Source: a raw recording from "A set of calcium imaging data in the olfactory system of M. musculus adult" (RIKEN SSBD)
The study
Two-photon GCaMP imaging in living mice of sensory neuron cell bodies, their axon terminals in olfactory bulb glomeruli, and mitral/tufted (M/T) cells. The experiments compare activity during nasal airflow and during odors at several dilutions.

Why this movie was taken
It is one trial of a concentration series that also includes valeraldehyde and blank trials. Odor here: benzaldehyde 1:2700 (read from the file label). The mouse is tracheotomized, with artificial sniffing, one cycle per 0.6 s (inferred). GCaMP3 (brighter when calcium rises) is in M/T cells, probably dendrites in glomeruli (inferred). Both panels show the same 437 x 24 µm strip, 0.66 µm per pixel, enlarged 3x. Top: fluorescence in gray, lightly smoothed. Bottom: dF/F against the mean of 48-53 s, blurred by 4 µm: black no change, red +30%, yellow +80%, white +150% or more, blue -25%, cyan -50%. Frames are 0.106 s apart, each the mean of 3 scans, from 48.0 to 69.9 s of a 73 s recording. Stimulus times are not recorded; onset near 55 s is inferred from other trials of the series. Detector offset is not subtracted; motion and bleaching are not corrected, so shifts can mimic changes.

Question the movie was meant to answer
Does M/T calcium signal change during this odor trial, and if so where, when, in which direction, and with any relation to the sniff cycle?

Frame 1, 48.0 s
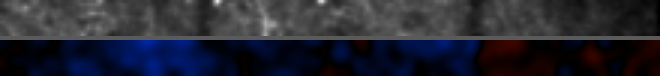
Mitral and tufted cells, the olfactory bulb's output neurons, are in their pre-odor state here, and their calcium is uneven rather than silent. Each principal M/T cell usually sends one apical dendrite into a single glomerulus, where its tuft receives glutamate from sensory axons that share one odorant receptor. Periglomerular and granule cells add inhibition, so an odor can raise or lower M/T calcium. Sensory neurons can also respond to airflow itself, so artificial sniffing may impose a 0.6 s rhythm even without odor. The trial asks whether dilute benzaldehyde changes that ongoing activity.

The GCaMP3-bearing neuropil is mottled, with a few bright points that may be dendrites or small somata. Two dark gaps divide it into territories, probably glomeruli or groups of them separated by vessels or unlabelled cells. Calcium signal is modestly below its 48–53 s mean in part of the first territory and patchily in the middle one, and slightly above it just past the second gap. Because this frame belongs to the baseline window, these differences show fluctuation around rest, not an odor response. Territories at different sniff phases could produce them, as could spontaneous activity or slight tissue motion; one frame cannot separate these.

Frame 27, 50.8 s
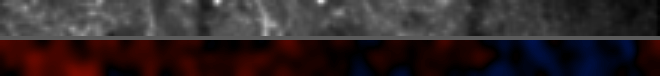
Before the inferred odor onset, M/T calcium is cycling with the airflow rather than climbing. The middle territory and the part of the first territory beside the first gap brighten and dim together about every 0.6 s, the inferred sniff cycle. Highs fall near 48.2, 48.9, 49.5, 50.0 and 50.7 s, with lows at 48.5, 49.2, 49.7 and 50.3 s. Most swings stay within 10% of the mean, a little more along the middle territory's bright branching process. The territory past the second gap swings by only 3–4% and nearly half a cycle out of step. The near end of the strip shows no clear rhythm.

M/T dendrites within a territory probably share input, as expected for tufts in one glomerulus. That input is likely driven by airflow: under artificial sniffing, sensory axons respond to airflow in about half of glomeruli (PMC13116878). Glomeruli receiving it at different sniff phases, or inhibition between them, could explain the opposition. Processes hold their lateral positions through each cycle, so lateral motion is an unlikely cause; a focus shift locked to the rhythm remains possible.

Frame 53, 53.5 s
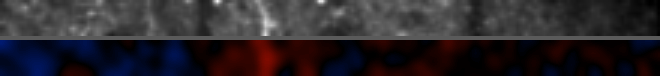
M/T calcium is still cycling around rest in step with the inferred 0.6 s airflow. The middle territory reaches highs at 51.2, 51.8, 52.5 and 53.0 s and lows at 51.0, 51.5, 52.1, 52.8 and 53.3 s, so the rhythm holds beat after beat. Swings stay near 5–10%, largest along the branching process, which reaches about 12% above rest. The dendrites beside the first gap follow the same beat less evenly. The territory past the second gap keeps its opposition, dipping slightly when the middle territory peaks and rising by about 6% at 52.1 s as that territory empties. The near end still has no clear rhythm.

The territories probably receive airflow-evoked input at different sniff phases, with inhibition perhaps sharpening the offsets. Without an airflow trace the sniff phase itself stays unknown. There is no sustained rise or fall, as expected before the inferred odor onset.

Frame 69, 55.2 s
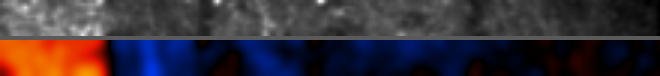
M/T dendrites at the near end of the strip have abruptly switched into a strong excitatory response, probably the first to benzaldehyde. Calcium there is near or slightly below rest through 55.1 s, then roughly 35 to 50% above it only 0.1 s later, far beyond the earlier fluctuations. In a no-odor trial of the same strip, this domain is still at rest at 55.2 s. The rise fills about 70 µm and ends at a sharp border, as expected if many tufts in one glomerulus, cut off by the field edge, share sensory input. The same bright points stay in place and simply brighten, which argues against tissue motion.

Until then the middle territory keeps its airflow rhythm, with highs at 53.6, 54.2 and 54.8 s. Just beyond the border, calcium is about 10% below rest, deepest (nearly 20%) along a thin process, and the middle territory's branching process dips by about 10%. Lateral inhibition through periglomerular or granule cells could do this. However, the thin process was already low at 54.0 and 54.9–55.1 s, and the branching process is no lower than in an ordinary trough of the rhythm. Whether the rise persists or follows the sniffs cannot yet be judged.

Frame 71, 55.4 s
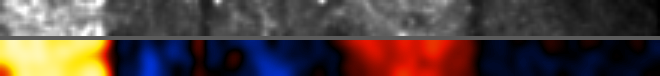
A second group of M/T dendrites has joined the response, so benzaldehyde probably recruits at least two glomeruli, with different latencies. At the near end, calcium climbs to about 90% above rest by 55.3 s and 110% by 55.4 s. The slowing climb suggests a burst of input nearing its peak, although GCaMP3 smooths the timing. The second domain, about 80 µm wide and bounded by the second gap, goes from slightly below rest at 55.2 s to about 13% above at 55.3 s and 25–30% at 55.4 s.

Intervening dendrites, including the branching process, stay below rest, so this is not a wave spreading through neuropil; separate sensory inputs are more likely. The second domain rises on the beat when its next airflow high was due, but about three times higher than before, so a later sniff phase could explain the delay as well as lower receptor affinity. The middle territory I treated as one unit thus holds at least two domains. The nearby dips have barely deepened. Yet the branching-process domain misses the high due on this beat, whereas in a no-odor trial it bursts to about 25% above rest at this moment. Benzaldehyde may therefore be holding it down, by inhibition or by reducing its sensory input.

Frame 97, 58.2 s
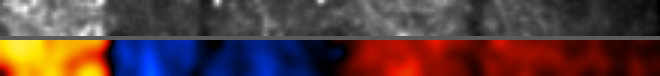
The odor response has become sustained but differs between glomerular domains: strong excitation that fades, weaker sniff-paced excitation, and prolonged suppression. Near-end M/T dendrites hold about 120–127% above rest from 55.6 to 56.5 s, then step down to roughly 60–70% by 58.2 s without crossing their sharp border. A no-odor trial gives at most about 25% here, so most of this response belongs to benzaldehyde. Receptor adaptation, presynaptic inhibition or local feedback inhibition could cause the decline; after a 30 s odor, M/T-layer habituation in mice was traced mainly to adapting sensory neurons (PMC4585128).

The second domain peaks every 0.6 s, at 44–55% above rest, with lows of 16–26% from 56.3 s. The far territory now peaks at 12–22%, about 0.1 s before the second domain. This is a change from their opposition at rest, so odor input probably shifts the phase.

Just beyond the near-end border, calcium sinks from about 5 to 16% below rest and almost loses its airflow rhythm. Inhibition or lost airflow-driven input could do this; elsewhere, suppressed M/T calcium nearly always came with reduced glutamate input (PMC8059884). The branching process dips deepest, about 25%, near 56.2 s, returns to rest at 57.9 s and falls again, so its suppression is intermittent.

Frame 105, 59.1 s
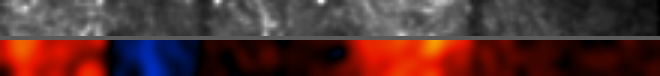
M/T dendrites in both excited domains keep rising and falling once per sniff. The second domain peaks at about 37% above rest at 58.4 s, falls to about 11% at 58.7 s, and recovers to about 36% by 59.0 s, one 0.6 s cycle. The far territory follows the same rhythm about 0.1 s earlier: elevated at 58.2 s, near rest by 58.6 s, raised again at 58.8 s. The branching process comes back near rest at 58.5 s, dips, and reaches slightly above rest at 59.1 s, so its "intermittent" suppression is probably sniff modulation. Glomeruli probably receive input at different phases of each sniff.

The near-end dendrites drop from about 65% to 30% between 58.3 and 58.6 s, rebound to about 42% at 58.8 s, and fall again. Each sniff thus still delivers a burst, but a smaller one, consistent with weakening input or feedback inhibition. Their neighbours stay suppressed up to the first gap throughout, easing only slightly from about 16 to 9% below rest. Sustained inhibition or lost tonic input would fit.

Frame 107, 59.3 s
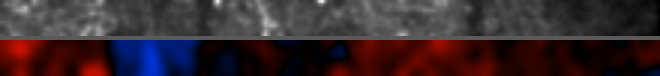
M/T dendrites in both excited domains lose calcium together as they enter the trough between sniff-paced bursts of input. The second domain falls from roughly 33% above rest at 59.1 s to 23%, then about 10% by 59.3 s. This low comes 0.6 s after the one at 58.7 s, keeping the beat.

Near-end dendrites drop from about 27% to 11%, another of the downward steps they have taken on each cycle since 57 s. Their response therefore decays in steps, with sniff modulation riding on adaptation or feedback inhibition. The suppressed neighbours stay about 10% below rest, nearly 20% along their thin process, and hardly take part.

The branching process and far territory change only slightly, which argues against uniform dimming. Structures hold their lateral positions, but the fall is fast for GCaMP3, so a small focus shift could exaggerate it.

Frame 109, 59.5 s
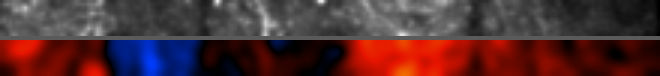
M/T dendrites in the second domain are refilling with calcium, probably because the next sniff has delivered a fresh burst of sensory input. Calcium there climbs from about 10% above rest at 59.3 s to 16% at 59.4 s and 31% at 59.5 s, brightest around one small spot that may be a dendrite or soma. This is the rise due about 0.6 s after the 59.0 s high, so the sniff-period rhythm continues.

The far territory moves first, rising to about 17% at 59.4 s and easing slightly as the second domain surges. That supports its earlier phase, by about one frame as on previous cycles.

Near-end dendrites rebound only slightly, from 11 to 16%, so their decay continues beneath weak modulation. Their suppressed neighbours stay about 10–15% below rest, nearly flat through the beat. The branching process remains near or slightly above rest, so a whole-field focus shift is unlikely.

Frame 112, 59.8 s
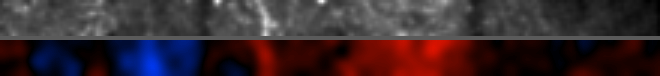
M/T dendrites at the near end have lost their odor response, while the sniff-paced rhythm continues in the second domain. Near-end calcium steps down again, from about 15% above rest at 59.5–59.6 s to rest by 59.8 s, with part of the domain slightly below it. Adaptation or feedback inhibition probably outweighs each fresh burst of input here. Falling odor concentration is a weaker explanation, because the second domain still fills on each sniff.

The second domain peaks at about 35% at 59.6 s, then falls to 18%, heading toward a trough about 0.6 s after the 59.3 s low. The far territory has already dropped near rest by 59.7 s, again leading it. The branching process instead rises to about 20% at 59.6–59.7 s and stays above rest, so it appears released from its earlier suppression, with its high slightly later than the second domain's. These opposing changes argue against uniform dimming. The suppressed neighbours remain about 10–12% below rest, nearer 20% along their thin process, so their inhibition or lost input outlasts the near-end excitation.

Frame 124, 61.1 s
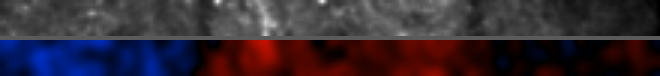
M/T dendrites in the second domain keep filling and emptying of calcium at the sniff period, so benzaldehyde input very probably arrives in sniff-paced bursts. Calcium peaks at about 36% above rest at 60.2 s and 32% at 60.8 s, with troughs near 10% at 59.9, 60.5 and 61.1 s. The cycles are 0.6 s apart, as they have been since the response began, and within this interval they barely fade.

The far territory again leads, raised at 60.0 and 60.7 s and near rest by 60.4 and 61.0 s. The branching process is weakest when the far territory is high, then stays raised at 61.1 s as the second domain empties, which supports its later phase.

Near-end dendrites now drop to about 10% below rest at 60.4 and 61.1 s, with partial recovery between. Outlasting inhibition or reduced airflow-driven input could cause this; a no-odor trial shows no such loss, so steady bleaching is unlikely. Their neighbours remain suppressed, but only by about 8% at 61.1 s.

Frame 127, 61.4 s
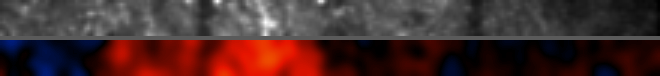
M/T dendrites that had been suppressed during the response abruptly become excited, the first clear reversal since odor onset. The near-end domain's neighbours climb from about 8–10% below rest at 61.1–61.2 s to about 16% above it at 61.4 s. Across the first gap, the branching process and surrounding neuropil reach about 28–37%. Structures stay in place and brighten mostly between the last two frames, suggesting a synchronous burst of input.

The second domain misses its beat: it stays near 10% through 61.3 s, then falls to near rest when its rhythm predicted another peak. The near-end dendrites recover to just below rest but do not share the burst, so the old sharp border holds with its sign reversed.

Benzaldehyde input has probably ended, letting airflow-driven input return with rebound excitation after inhibition. The offset time is not recorded, but other trials of this series, including one without odor, also change at about 61.3–61.6 s, which points to a shared end of stimulus. One late-phase sniff burst could still look similar at this moment. The opposite changes across sharp borders argue against whole-field motion.

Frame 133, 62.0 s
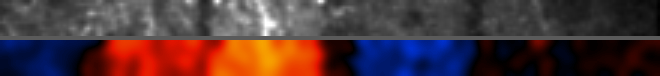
M/T dendrites now show a near mirror image of the odor response, probably because benzaldehyde input has ended and airflow still drives the circuit. The formerly suppressed neighbours and the branching-process domain reach about 28% and 36% above rest by 61.5 s, with 45% along the process itself. They ease to about 10% and 20–25% by 61.7–61.8 s, then climb again to about 27% and 48% at 62.0 s, nearly 60% along the process. This second peak, about one sniff cycle later, weakens my single-burst alternative. The branching-process domain far exceeds its baseline swings, so release from inhibition or rebound excitability probably amplifies each airflow burst. In other mice, M/T responses after odor offset were likewise inverted relative to the odor response (PMC13066794).

The second domain loses its rhythmic peaks and sinks to about 10–15% below rest. Lost odor input plus lingering feedback inhibition, or depressed sensory terminals, could explain this.

Near-end dendrites briefly return to rest at 61.7–61.8 s, while their neighbours ebb, then dip again. The far territory is weakly raised at the same time, so different sniff phases persist after the switch.

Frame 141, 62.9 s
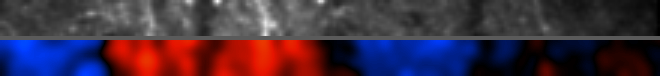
M/T dendrites that were suppressed during the odor response complete a third sniff-paced burst after the reversal, so repeated airflow-driven input now explains it better than a single rebound. The near-end domain's neighbours fall from about 27% above rest at 62.0 s to roughly 8% at 62.5 s, then refill within about 0.3 s to 36%, strongest along their thin process, where they approach 50%. The branching-process domain ebbs only to about 31% and peaks at about 43% at 62.6–62.7 s, slightly earlier. It keeps far more calcium between bursts than its neighbours do, so a standing excitation probably lies beneath its airflow rhythm.

Near-end dendrites sink from about 5% to nearly 20% below rest. They keep falling while their neighbours both ebb and refill, which argues against simple cycle-by-cycle lateral inhibition; lingering feedback inhibition, adapted sensory neurons or depressed terminals fit better. A no-odor trial shows no such fall, so bleaching is unlikely. The second domain stays about 15% below rest with little rhythm, consistent with lost benzaldehyde input. The far territory is near rest.

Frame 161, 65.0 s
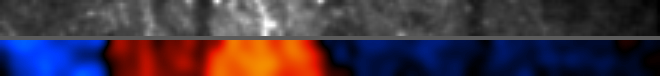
M/T dendrites in the branching-process domain hold a sustained post-reversal excitation, now more than 3 s old, with bursts riding on it every 0.6 s. Calcium there jumps from about 29% above rest at 63.0 s to 52% at 63.3 s, falls to 25% at 63.6 s, and keeps cycling to highs of 41, 48 and 46% at 64.0, 64.5 and 65.0 s. The neighbours cycle too, about one frame later or less, between roughly 5–11% and highs of 16–29%. Unlike the branching-process domain, they empty almost to rest on each cycle. Airflow input therefore probably reaches both, on top of a plateau in only one.

The plateau lasts too long for a brief membrane rebound. Prolonged disinhibition amplifying airflow input could explain it, although a delayed odor-offset response is possible; inverted offset responses lasting several seconds occur in M/T dendrites of other mice (PMC13066794).

Near-end dendrites settle about 20% below rest, while the second domain recovers from about 15% to 7% below. Their different courses suggest that suppression is domain-specific, rather than a general loss of signal.

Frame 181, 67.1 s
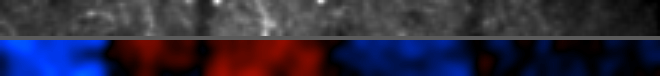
The M/T dendrites in the branching-process domain are losing some of their sustained excitation, while airflow-driven bursts continue on top of it. Calcium highs there decline from about 46% above rest at 65.0 s to 38% at 65.5 s, 34% at 66.3 s and 31% at 66.8 s. Lows drop from 28% at 65.3 s to 16, 23 and 13% by 67.1 s, so the prolonged disinhibition or delayed odor-offset response I suggested is probably weakening.

The near-end domain's neighbours follow the same 0.6 s beat about one frame later. They empty to near rest at 65.4 and 66.7 s and to about 6% at 66.1 and 67.1 s, with highs of 18–24% between. Their input may reach a separate glomerulus slightly later in the sniff.

The second domain regains weak modulation on the same beat, dipping to about 10–13% below rest at 65.3 and 67.1 s and touching rest at 66.8 s, so airflow input probably reaches it again. Near-end dendrites hold steady at about 20–25% below rest, with no rhythm; lasting inhibition or lost input could explain this.

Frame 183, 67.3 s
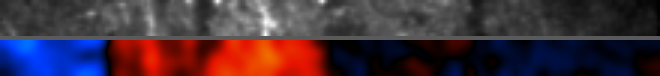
M/T dendrites in the branching-process domain are refilling in a rapid new burst, probably as the next airflow cycle delivers sensory input. Calcium climbs from about 13% above rest at 67.1 s to 25% at 67.2 s and 34% at 67.3 s, reaching about 44% along the process itself. This is the rise due on the 0.6 s beat after the 66.8 s high, and it may not have peaked. It also qualifies my claim that the excitation is fading: the troughs have deepened, but a burst can still match or exceed the last highs.

The near-end domain's neighbours barely change until 67.2 s, then jump to about 20%, strongest along their thin process at nearly 30%. Their lag of about 0.1 s resembles the one at 62.6–62.8 s and suggests slightly later input to a separate glomerulus.

The second domain recovers from about 10% below rest to rest. Near-end dendrites stay about 20–25% below, so the burst does not reach them visibly, which also argues against whole-field brightening.

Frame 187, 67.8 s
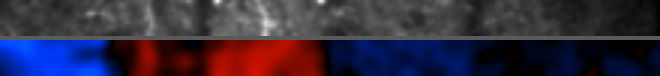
M/T dendrites in the branching-process domain and the near-end domain's neighbours finish one burst and empty again, completing another sniff-period cycle. Both crest around 67.5 s: the branching-process domain reaches about 38% above rest, more along the process, and the neighbours about 26%, with nearly 40% along their thin process. Most of the fall comes after 67.6 s. By 67.8 s the branching-process domain is near 20% and the neighbours near 8%, about 0.7 s after the 67.1 s low. Input probably pauses between airflow pulses while calcium is cleared, with GCaMP3 smoothing the decline.

The two share their crest frame, although the neighbours rose later and stay high slightly longer, so the lag between them is less than one frame on this cycle. The branching-process domain keeps more calcium in its trough, consistent with residual disinhibition.

The second domain slips from rest to about 8% below, with the same rhythm. Near-end dendrites stay 20–25% below rest, so their loss of signal still shows no recovery.

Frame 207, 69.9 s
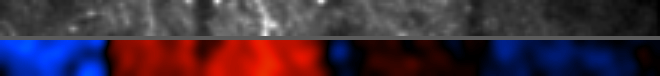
M/T dendrites end the movie still paced by what is probably airflow, but they have not returned to their pre-odor balance. The branching-process domain reaches about 25–30% above rest at 68.1, 68.7, 69.3 and 69.9 s, a high every 0.6 s, and still holds about 15% at its lows, so residual disinhibition or a slow odor-offset response probably persists. Its neighbours refill to about 12–21% on the same beat, more along their thin process at 68.1 s, but empty to rest at 69.1 and 69.6 s.

At 68.5 and 69.2 s the branching-process domain is already refilling while its neighbours are nearly empty, which supports slightly later input to the neighbours.

The second domain now rises slightly above rest on most highs while the far territory dips, resembling their baseline opposition, so its suppression has largely lifted. Near-end dendrites stay about 20% below rest. No comparable loss occurs in a no-odor trial, and this domain brightens again before later trials of the series, so lasting inhibition or depressed sensory input is more likely than bleaching.

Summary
Mitral and tufted (M/T) cells receive sensory-axon input through dendritic tufts in glomeruli, while local interneurons add inhibition. From 48 to 55.1 s, M/T calcium cycled by about 5–10% around rest every 0.6 s in all but the near-end domain, with the far territory nearly half a cycle out of step, probably because airflow drives glomeruli at different sniff phases. At 55.2 s the near-end domain was abruptly excited, peaking about 127% above rest near 55.9 s and falling in steps to rest by 59.8 s. The second domain joined at 55.3–55.4 s and kept cycling, with highs of 30–55%, until about 61 s. Between them, the near-end domain's neighbours stayed suppressed and almost lost their rhythm, and the branching-process domain was suppressed intermittently. Around 61.4 s the pattern reversed: both intermediate domains rose above rest, the branching-process domain reaching about 50%, while the second domain sank to about 15% below rest and the near-end domain to 20%. Benzaldehyde input probably ended then, leaving airflow acting on a circuit with altered input or inhibition. By 69.9 s the second domain was near rest, but near-end dendrites remained about 20% below it and the branching-process domain stayed raised; its neighbours still peaked above rest but emptied to rest between bursts.

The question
Largely answered. M/T calcium clearly changes, in both directions and by domain. Excitation appears at the near end from 55.2 s and in the second domain from 55.3–55.4 s; suppression lies between them. The signs reverse from 61.4 s. Stable structures and opposite changes across sharp borders make motion an unlikely explanation for these main effects.

A relation to the sniff cycle is strongly supported: a 0.60 s period, matching the inferred sniff, runs through baseline, odor and aftermath in most domains, and the no-odor trial has it too. Its tie to airflow still rests on an inferred sniff rate, and a rhythmic focus shift cannot be fully excluded.

Most of the large response belongs to the odor. The no-odor trial also changes near 55.3 s, but only by about 25%, at the near end and briefly in the branching-process domain; valve switching or residual odor could cause that. Bleaching does not explain the late near-end loss, which is absent without odor and recovers before later trials.

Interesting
1. Excited domains differ in dynamics: near-end dendrites decay to rest in about 4 s, faster at 1:100, while the second domain falls from about 55 to 35% and then holds. Sensory adaptation probably differs between glomeruli; after a 30 s odor, M/T-layer habituation was traced mainly to sensory neurons (PMC4585128). The difference is clear; the cause is a guess. Imaging sensory terminals in the same glomeruli would test it.

2. Suppressed domains become excited after the reversal, for more than 8 s with a plateau in the branching-process domain. Inverted M/T offset responses lasting seconds are known in mice (PMC13066794). The suppression does not need near-end excitation: with valeraldehyde 1:8100 the same domains are suppressed while the near end is not excited. The second domain could still inhibit them, or their sensory input could fall, as suppressed M/T calcium usually comes with reduced glutamate input (PMC8059884). I am confident of the reversal, not the mechanism. Glutamate imaging in these glomeruli, blocked local inhibition and stopped airflow after offset would separate these.

3. Sniff phase depends on odor. The far territory is nearly half a cycle from the second domain at rest, leads it by only about 0.12 s during benzaldehyde, and returns to opposition afterward. The branching-process domain is almost in step with the second domain at rest and lags by about 0.07 s during odor. My confidence is good for the far territory and moderate for lags below one frame. Faster imaging with recorded airflow and altered sniff rates would distinguish fixed phase from fixed delay.

